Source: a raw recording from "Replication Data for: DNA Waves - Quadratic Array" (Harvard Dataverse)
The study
Cell-free polymer physics. Purified, fluorescently stained DNA solutions are driven by pressure through a square array of fixed micropillars. DNA length, concentration, buffer and pressure vary between recordings. There are no cells or enzymes.

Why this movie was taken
It is one condition of that collection: phage T4 DNA (about 166 kbp), 422 ng/µL in 5x TE with beta-mercaptoethanol (inferred 3%), nominally 1000 mbar. When the pressure was switched on or off is unknown. Single-panel widefield fluorescence, 10x; field mid-array (inferred from the file name). Grey is DNA-bound dye (YOYO-1 per the paper); brightness roughly follows local DNA amount and illumination. Pillars (pitch about 18 µm) and walls are dark. About 1.60 µm/pixel (inferred). The 225 consecutive raw frames, 21.0 ms apart with 19 ms exposure, cover 27.62 to 32.33 s of a 60 s recording, so the start and end are not shown. Flow direction along the channel is not recorded, and fluid can pass several pillars between frames. Single molecules are not resolved. Contrast is fixed within this movie (gamma 0.8) and not comparable with others. It was not chosen for what it shows and may be uneventful.

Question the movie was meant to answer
How is the DNA distributed among the pillars under this pressure, and does that distribution change over time?

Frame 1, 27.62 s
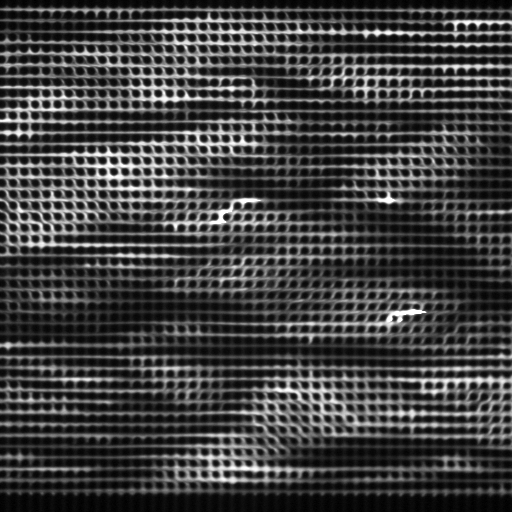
The system is a crowded solution of phage T4 DNA, long flexible coils bound by YOYO-1, pushed through a square forest of fixed pillars. At 422 µg/mL, the coils should overlap and entangle many times over, making the liquid viscoelastic: chains stretch as they squeeze through gaps, store elastic tension, and relax slowly, probably too slowly to recover before the next pillar. In other polymer flows through posts, such tension destabilises the flow even when inertia is negligible. The recording asks whether DNA stays evenly spread under pressure or organises into patterns that change.

Here the DNA is already strongly uneven. In many places it lies in thin continuous lanes between pillar rows, leaving the spaces between successive pillars within a row dark. Elsewhere, patches many pillars wide also carry DNA across those spaces, as slanted bridges leaning one way in some patches and the opposite way in others. This suggests locally sideways-tilted flow or stretching, though motion blurs within each exposure. A few very bright strands, one stepping across several rows, are probably dense, entangled DNA clumps, either passing or snagged. One frame cannot show whether these patches travel, or which way the fluid moves.

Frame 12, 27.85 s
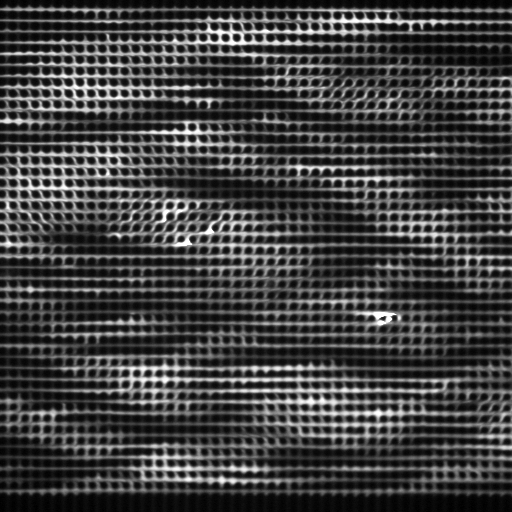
The DNA pattern is travelling. Over 0.23 s the bridged patches shift toward one end of the channel, the edges and bright cores I can follow by roughly three to seven pillar spacings, or about 0.2 to 0.5 mm/s, reshaping as they go. The bright clumps move the same way, some only two or three spacings, so they are not firmly stuck; they probably drag and rehook on pillars. This suggests the flow direction, but the liquid itself may run faster than the pattern.

The strand that stepped across several rows slips about two rows sideways, following the lean of the bridges around it. That supports locally tilted flow. A bright piece appears beside it, perhaps shed by the strand or newly arrived. Ahead of it, bridges with this lean now spread, and a DNA-poor pocket opens where they meet the oppositely leaning patch. Elastic tension in entangled chains could drive such moving redistribution, though no tension is measured here.

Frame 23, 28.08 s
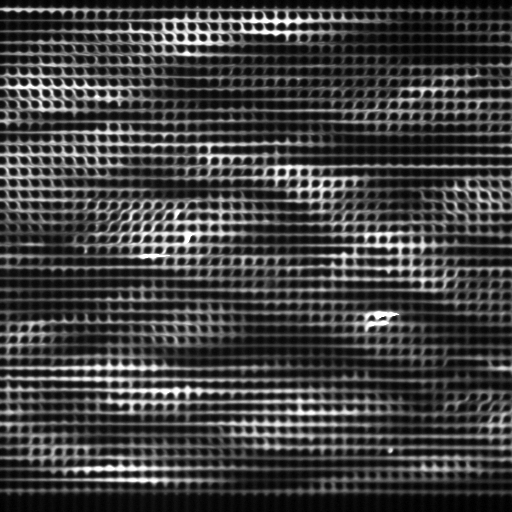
The DNA pattern keeps travelling toward the same end of the channel, with most patches I can follow advancing about three to seven pillar spacings in 0.23 s, while one dense clump does not go with them. This very bright tangle, which had been creeping downstream, now stays within about a spacing and changes shape instead: its DNA shifts toward the neighbouring lane, forming two arms on either side of a pillar row. It is probably draped around pillars and held against the flow, so at least this clump has become snagged for now. The smaller clumps in the slanted patch do creep along, still drifting sideways with its bridges.

Upstream, a new patch with oppositely leaning bridges enters, and a DNA-poor wedge separates it from the patch ahead. That fits alternating sideways flow, perhaps elastic in origin, carried along with the DNA. A compact speck, if it is one object throughout, averages about 0.85 mm/s until it slows near 28.08 s, hinting that liquid outruns the patches.

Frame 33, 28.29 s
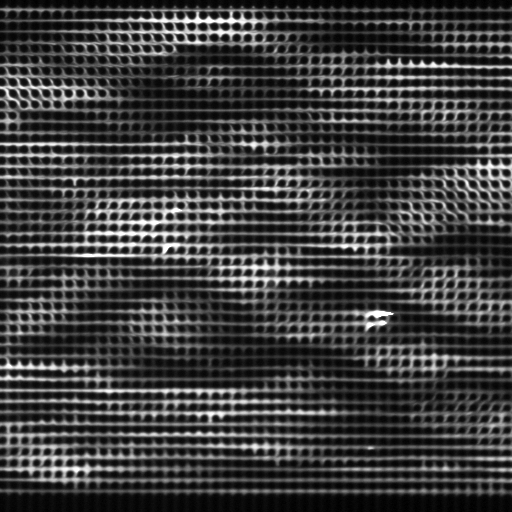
The DNA keeps redistributing, and the motion is clearly stop-and-go. Most patches still advance, some by three or four pillar spacings, but the slanted patch stays almost in place while its bridges become more upright. Its sideways-tilted flow is probably easing, so lean belongs to a passing flow state rather than to a fixed place.

Within that patch, a dense clump hangs between two lanes for roughly 0.1 s, then slides along a lane and drops partway toward the next, nearly two spacings in all. This looks like catching on a pillar and slipping free. Beside it, a short bright strand draws out into a lane roughly twice as long, consistent with entangled DNA being stretched by flow. The large tangle stays snagged.

The compact speck pauses, then hops, covering under two spacings (about 0.15 mm/s), so even a small object is repeatedly caught or slowed, and its average speed probably understates how fast the liquid runs. Upstream, the oppositely leaning patch spreads forward, while downstream bridges with that lean thin into lanes.

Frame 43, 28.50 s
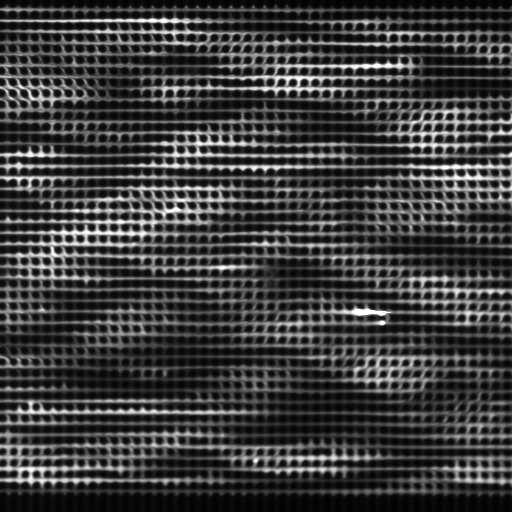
The flow is reeling the snagged tangle around its pillars like a rope. Its DNA drains from one arm, leaving a small bright bead, while the other lengthens along its lane by roughly one to two pillar spacings downstream. The upstream end barely moves. This reverses the earlier spread into two lanes and suggests unequal drag on the arms, with the tangle still held; tension is not measured.

Around it, the DNA keeps redistributing. The upstream patch that leaned strongly becomes fainter and more upright while its leading edge creeps forward, as happened earlier in the slanted patch, supporting lean as a passing flow state. In neighbouring rows, a patch leaning the opposite way arrives and brightens, its DNA filling the spaces between pillars. Where a bright mid-array patch has moved on, a DNA-poor pocket opens. Probably uneven, tension-coupled flow gathers chains in some patches and depletes others, although passing concentration differences could contribute.

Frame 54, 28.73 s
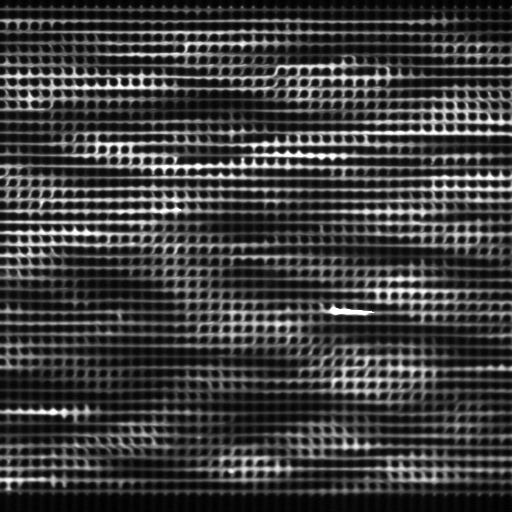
The flow pulls the snagged tangle free, like a rope slipping off a pulley. The small bead, the remnant of its short arm, is drawn around the pillar to the trailing end of the long arm, leaving one strand. That upstream end stays put until about 28.65 s, then slides roughly one and a half pillar spacings downstream in 0.08 s, about 0.3 mm/s. The short arm's loss probably left the drag on the long arm unopposed. In DNA electrophoresis through posts, hooked chains unhook similarly; this is a larger entangled bundle.

The surrounding DNA moves unevenly. One dense lane segment, if it is the same DNA throughout, runs at about 1 mm/s, while the patch beside the released tangle extends by only about two spacings. Lanes may therefore be fast paths between slower, bridged regions. Upstream, bridges in one patch stand up and then lean the opposite way, suggesting that local sideways flow reverses or that differently tilted flow arrives. The compact speck also crosses into the next lane.

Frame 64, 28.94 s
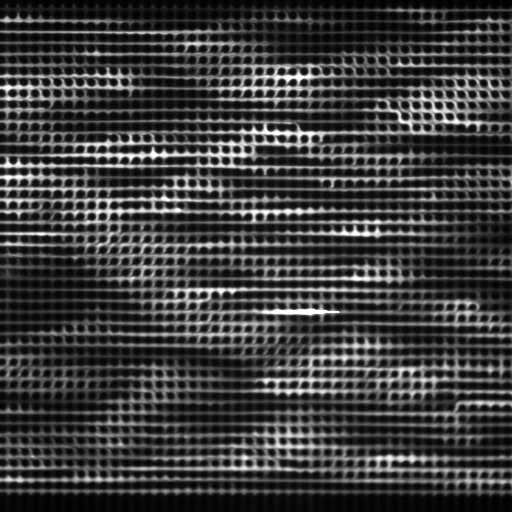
The freed tangle catches again, and its length follows its hold on the pillars. At first its upstream end runs about two pillar spacings downstream in 0.06 s, while the downstream end advances less than one. The strand bunches from about four spacings to under three and bulges toward the neighbouring lane. Its front was probably held up while the rear slid in; elastic recoil could contribute. Then the upstream end nearly stalls and the front runs ahead at roughly 0.7 mm/s, drawing the DNA into a thin strand about seven spacings long. A rear hook plus drag on the front would explain this, so unhooking did not end its snagging.

Elsewhere the pattern remains unsteady. An upstream bridged patch advances about five spacings, and its front sharpens into DNA stepping across several rows, probably gathered where sideways-tilted flow meets faster lanes. A strand stepping the other way holds its place until about 28.84 s, then gives way to a compact bright core slightly downstream, again suggesting temporary hooking.

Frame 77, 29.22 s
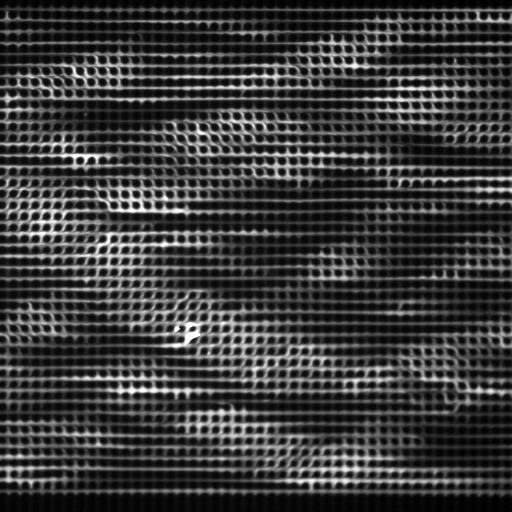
The stretched tangle loses its rear hold and crumples as its front meets sideways-tilted flow. Until about 28.99 s the front leads and the strand stays over seven pillar spacings long. Then the front turns into the neighbouring lane, following the lean of the surrounding bridges, while the rear rushes in, averaging nearly 2 mm/s by 29.09 s. The strand halves in length, then stays almost in place, its dense DNA wrapped around pillars across about three lanes. Renewed snagging at the front would let the rear catch up; elastic recoil and fast lane flow probably both contribute, so this speed does not measure the liquid alone.

Around it, slanted patches join into a long diagonal band, while an oppositely leaning patch spreads across several rows nearby. One bridged patch advances about three spacings by 29.09 s, then only about one more, suggesting that bridged regions move slowly and unsteadily. Farther upstream, a stepped strand's corner stays within about one spacing, probably held by pillars.

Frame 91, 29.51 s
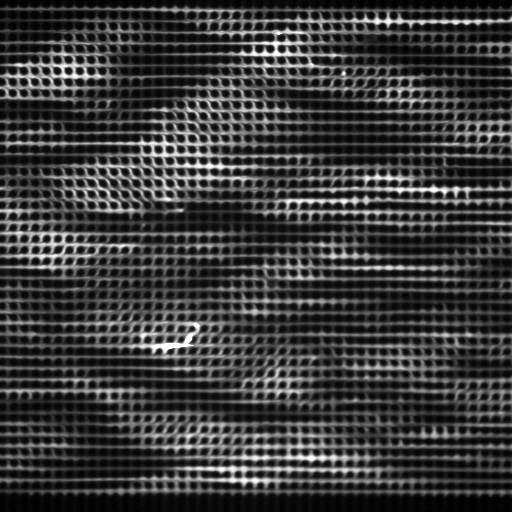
The flow draws the snagged tangle out again, this time into two unequal arms. Its upstream bend stays within a fraction of a pillar spacing throughout, while dense DNA shifts from the bend into one lane, whose arm lengthens by about two spacings. A thinner arm two lanes away reaches about two spacings downstream at first, then shortens from about 29.38 s to less than one spacing by 29.51 s. The tangle is probably hooked over pillars in a U, and the greater drag on the longer arm is probably starting to reel the shorter one in, though the bend has not yet slipped.

Several patches with the same lean meanwhile merge into one long diagonal band. One extends downstream by about four spacings as its bridges tilt strongly, while a bright strand end at its rear barely moves, probably snagged. The bridges lean across the band rather than along it, suggesting a coordinated sideways-flow region wider than any clump, perhaps coupled elastically. The oppositely leaning band dims around its middle, so DNA gathers in one band as another thins. Upstream, the stepped strand held by pillars fades by about 29.37 s.

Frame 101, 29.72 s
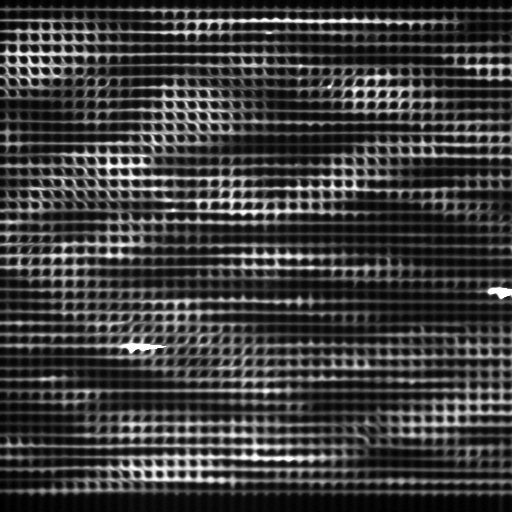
The flow pulls the tangle off its hook again. The thinner arm drains first, gone by about 29.55 s, while the bend stays put until about 29.58 s; the bend then straightens, and the DNA lies in a single lane by about 29.66 s. Its upstream end slides nearly three pillar spacings in all, about 0.4 mm/s. This repeats the earlier unhooking: unequal arms probably leave the drag on the longer one unopposed. A second very bright clump enters from upstream by 29.66 s.

A different compact speck, near the opposite wall from the first, slips into the next lane around 29.62 s, sideways in the direction its neighbouring bridges lean. That supports reading lean as tilted flow, although one speck is thin evidence.

Mid-array, DNA bridges advance about five spacings into a DNA-poor gap, mostly by 29.66 s, and meet the oppositely leaning band, with a stepped front where they converge. That long band now narrows and loses its bright far end, so its merger was temporary.

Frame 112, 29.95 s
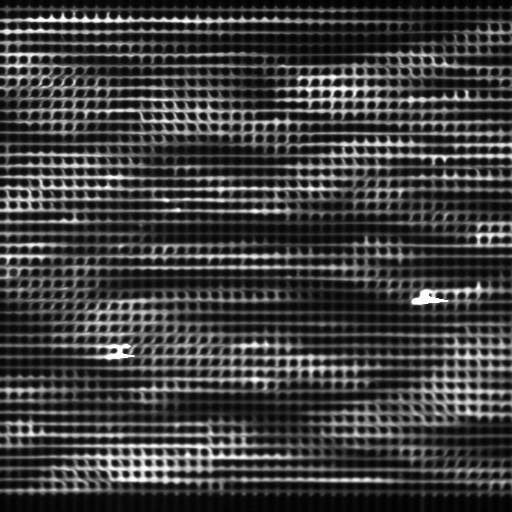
Both dense tangles fold across neighbouring lanes as their fronts are held back and their rears catch up. The older one advances about one pillar spacing until roughly 29.81 s, then its front nearly stalls. Its upstream end keeps closing in, shortening it from about four spacings to two and a half, with DNA linking two lanes around pillars.

The newer clump travels nearly seven spacings, slowing from about 0.65 to 0.4 mm/s. Its dense body contracts from about six spacings to three after 29.85 s, and by 29.95 s much of it has dropped into the next lane. Drag on pillars probably brakes both fronts; elastic recoil and sideways flow may help. Repeating the behaviour in a second clump suggests it is not peculiar to the first.

Below them, a diagonal band extends several spacings downstream as its bridges tilt and its bright core spreads. The stepped strand ahead of it lingers within about a spacing, then fades by 29.95 s, again consistent with temporary hooking.

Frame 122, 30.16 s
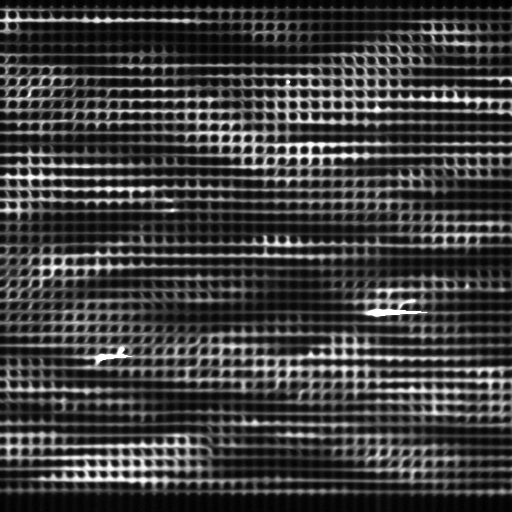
Flow drags the newer tangle sideways across pillar rows, then draws it out again. Its front advances over a pillar spacing by 30.00 s, then slows while its rear keeps closing in, and by 30.06 s the DNA is wrapped around pillars across neighbouring lanes. From 30.10 s the dense body runs along the next lane, nearly doubling that strand to over five spacings. Its upstream tip ends up slightly farther back, so DNA probably also drops in from the adjoining lane, where a curved arm persists.

The older tangle slides about one spacing, losing most of its upper-lane loop, but its rear barely moves, suggesting it is still held. A small bead behind the newer tangle hops one spacing, then stays put after 30.00 s, consistent with snagging.

Nearby, a strongly leaning bridged band breaks up, much of it into lanes, while an upright-bridged patch ahead advances at about 0.5 mm/s. Toward the opposite wall, a travelling patch joins a diagonal band. Gathering and depletion thus continue without settling.

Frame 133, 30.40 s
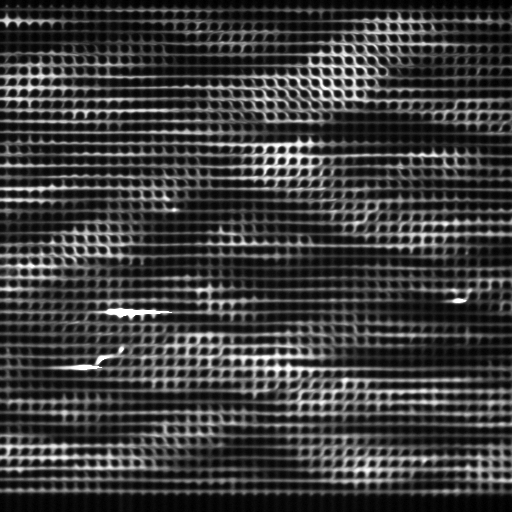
The newer tangle breaks loose and sprints along a single lane, showing how fast flow can run between the slow patches. Its curved side arm disappears by 30.25 s, probably releasing drag on the neighbouring pillars. The front accelerates from about 1 to nearly 3 mm/s by 30.31 s while the strand draws out from under six pillar spacings to about ten. It crosses a DNA-poor stretch, then slows to about 1 mm/s among bridged lanes, and its rear catches up, shortening it to roughly six. This strengthens the reading of lanes as fast paths and bridged regions as brakes, though elastic recoil could help shorten it.

The older tangle keeps its upstream tip hooked, but after 30.27 s its DNA spills into the next lane and lengthens downstream by about four spacings. A third clump enters near 30.27 s and drops a lane by 30.40 s.

Toward one wall, a diagonal band gathers DNA and brightens as a depleted pocket opens beside it, so the distribution remains unsteady.

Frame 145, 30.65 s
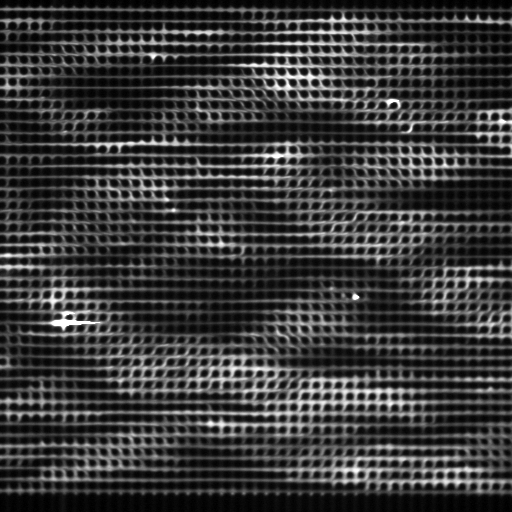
The older tangle finally lets go and is swept out of view, while the newer one brakes and folds again. The older tangle's curved upstream arm drains into its lane by 30.48 s; once straight, its rear runs downstream at roughly 1 to 1.5 mm/s. As in earlier releases, losing the side arm probably freed it from the pillars holding it.

The newer tangle's front slows from about 0.6 mm/s to almost nothing by 30.56 s. Its rear closes in, halving it to three spacings, and DNA then drops into the next lane, encircling a pillar. Nearby lanes become bridged, perhaps because the clump diverts flow.

The third clump sprints at about 1.2 mm/s, then stops as a compact bead beside a bridged patch, again consistent with bridged regions acting as brakes. Another bead never moves while DNA patterns pass it, so it is probably caught.

The bright diagonal band fades along its rear, so gathering remains temporary.

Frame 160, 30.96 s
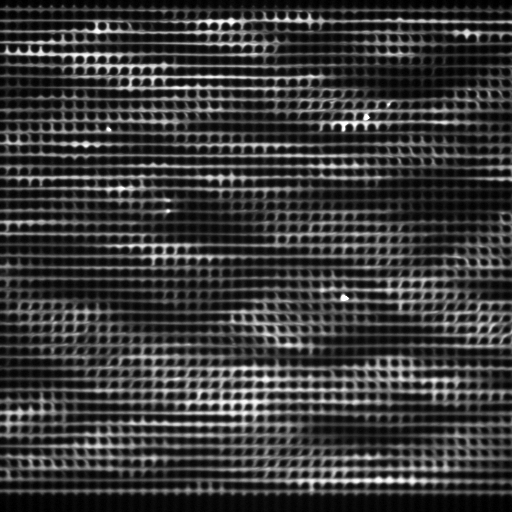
The flow finishes clearing the newer tangle: its loop around the pillar drains by 30.69 s, leaving one straight strand whose rear speeds up from about 0.3 to 1 mm/s or more before it leaves view by 30.86 s. As in earlier releases, losing the loop probably freed it.

A smaller hooked strand shows a slower escape. Its DNA bunches beside the pillar, drops sideways along the lean of the surrounding bridges, and creeps about two spacings downstream, while a small bead stays at the original hook, perhaps a piece left caught. Next to it, a bridged patch collapses into a dense lane strand about nine spacings long, then its bright part shortens to five or six and sprouts bridges as its front passes the snagged clump. Snagged DNA may act as a local brake.

The stopped third clump holds until about 30.82 s, then shifts only one spacing; the caught bead barely moves. Near both walls, DNA-poor pockets open as bridged patches move on or thin into lanes, so the distribution remains unsettled.

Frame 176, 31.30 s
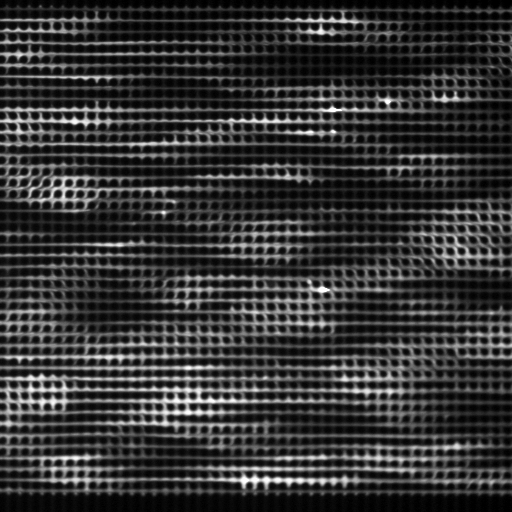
Several small DNA clumps let go in different ways, while a slow bridged region builds nearby. One compact bead barely moves until about 31.03 s, then draws into a thin strand and runs off at roughly 0.8 mm/s by 31.19 s, merging into a bridged patch downstream. It probably unhooked and uncoiled in a fast lane. The strand that had crept from its hook waits until about 31.07 s, slips back into the lane it had half left and advances about three pillar spacings, while the bead at the original hook stays put and brightens by 31.30 s, perhaps catching passing DNA. Another clump crosses one lane but creeps only two spacings.

Farther downstream, two oppositely leaning patches form with a DNA-poor wedge between them, consistent with flow diverging sideways. The one nearer mid-channel brightens, and after 31.19 s its upstream edge nearly stops while the bridges downstream tilt strongly. DNA probably piles up where flow slows, possibly through elastic tension. Elsewhere, a large depleted pocket opens near one wall, and the DNA signal of the whole field falls by about a tenth, mostly after 31.19 s, so more DNA now leaves the field than enters it.

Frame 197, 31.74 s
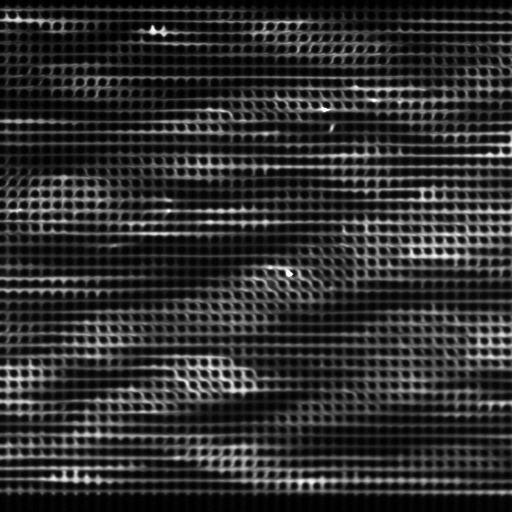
A DNA-poor stretch sweeps down the array, even as tilted flow sorts DNA into a new patch. The field's DNA signal falls by roughly another tenth to a minimum near 31.67 s, and markedly depleted areas grow to about a fifth of the field. The upstream end is poorest first, near 31.42 s, and mid-field about 0.2 s later, so depletion travels with the flow at roughly 1 mm/s; a mid-array strip brightens meanwhile, which argues against a lamp change. Fewer chains probably arrive behind a crowded stretch, as in the travelling concentration waves known from DNA in square pillar arrays [PMC10893274].

Toward one wall, a bright bridged region splits by 31.53 s: its downstream part moves on and fades, while DNA gathers behind it. This patch's upstream corner then stays within a fraction of a pillar spacing as its bridges tilt strongly, so pillars or slow flow probably hold it.

Mid-array, a dense clump creeps about three spacings and one to two rows sideways, following the lean of nearby bridges, then stalls after 31.59 s while a thin arm extends downstream, consistent with hooking. The oppositely leaning downstream patch stays put, but its bridges stand up and dim, so lean can change without the patch moving. Near the other wall, a bright patch condenses into a clump, while small beads remain caught nearby.

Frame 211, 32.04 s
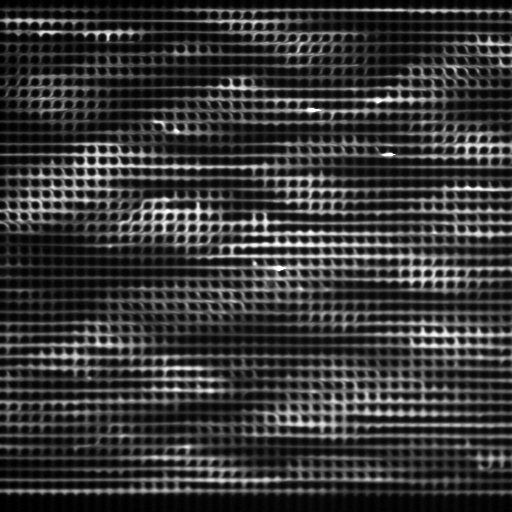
DNA returns to the field, and neighbouring lanes turn a DNA-poor wedge into a dense zone. The field's DNA signal rises by about a fifth from 31.74 to 32.04 s, the upstream side first, so the depleted stretch passes on downstream. Between roughly 31.85 and 32.04 s, dense lanes push about nine pillar spacings downstream past the snagged mid-array clump, close to 0.9 mm/s. Ahead of them, lane DNA spreads into bridges and gathers from about 31.89 s into a bright, tilted patch whose stepped downstream edge barely moves after 31.99 s. DNA is probably arriving faster than it leaves there.

The snagged clump slips only about one spacing and straightens into a single lane, while surrounding bridges dim and become more upright, again suggesting that sideways flow eases. The pinned patch nearer one wall also loosens: its corner retreats and its tilted bridges largely collapse into lanes.

Elsewhere, a small strand unhooks, draws out, and, if the same DNA, runs about fifteen spacings at roughly 1 mm/s before bending across two lanes. Another clump appears by 31.85 s, then stays put, consistent with snagging. Fast passage and local capture thus continue side by side.

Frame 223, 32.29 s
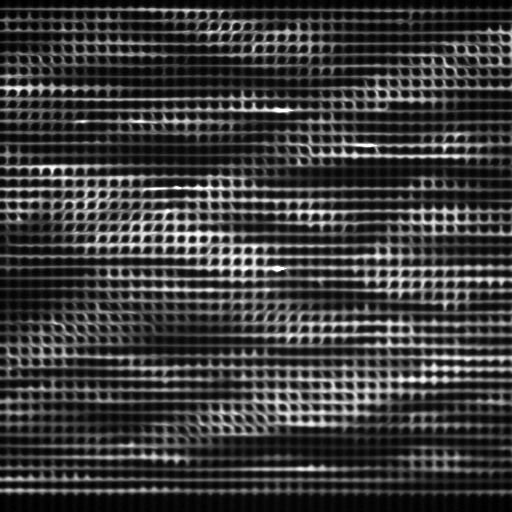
The fast lanes now feed a bridged brake zone. A bright strand in one lane, if it is the same DNA throughout, covers about twenty pillar spacings by 32.16 s (near 3 mm/s), then slows from roughly 1.5 to 0.4 mm/s as it enters bridged lanes. This again fits lanes as fast paths and bridged regions as brakes. Beside it, the dense lanes that passed the snagged clump spread into bridges by 32.12 s. Their DNA joins the tilted patch ahead in one long diagonal band, whose edge spreads downstream again, so its stall was brief.

The snagged clump loses its small side bead by 32.16 s but does not move. Losing a side arm is therefore not always enough for release; another hold probably remains.

Another tangle crosses one lane and starts drawing out downstream. Toward one wall, strongly tilted bridges fill a DNA-poor pocket, while a depleted wedge opens between two oppositely leaning patches. By the end of this recording, the DNA has not settled into a steady distribution.

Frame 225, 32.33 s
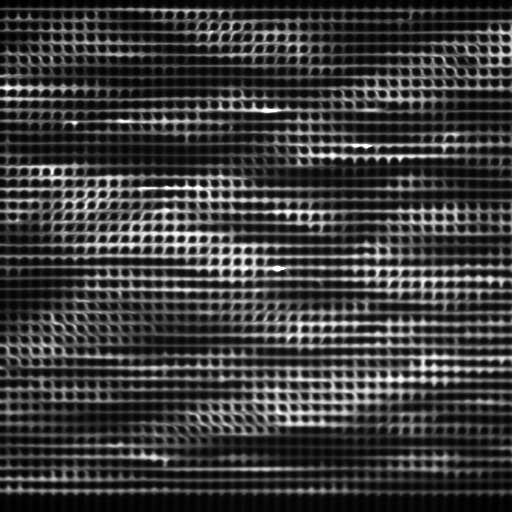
Over these last 0.04 s the DNA keeps its overall pattern, but fast and held DNA still sit side by side. The snagged mid-array clump does not move, and the strand braking beside it in the bridged lanes creeps forward by less than half a pillar spacing. The long diagonal band's edges also barely shift. By contrast, dense DNA in a lane through the depleted zone near one wall advances about four spacings, if it is the same DNA, at well over 1 mm/s. That again fits open lanes as fast paths and bridged regions as brakes.

Smaller clumps move about one to one and a half spacings, and one bead starts to drop sideways toward the next lane. Elsewhere, a dense lane sprouts short bridges along one side, so DNA is spilling into the spaces between pillars, probably as local flow slows or tilts. The recording ends with the distribution still uneven and changing; its later fate is not shown.

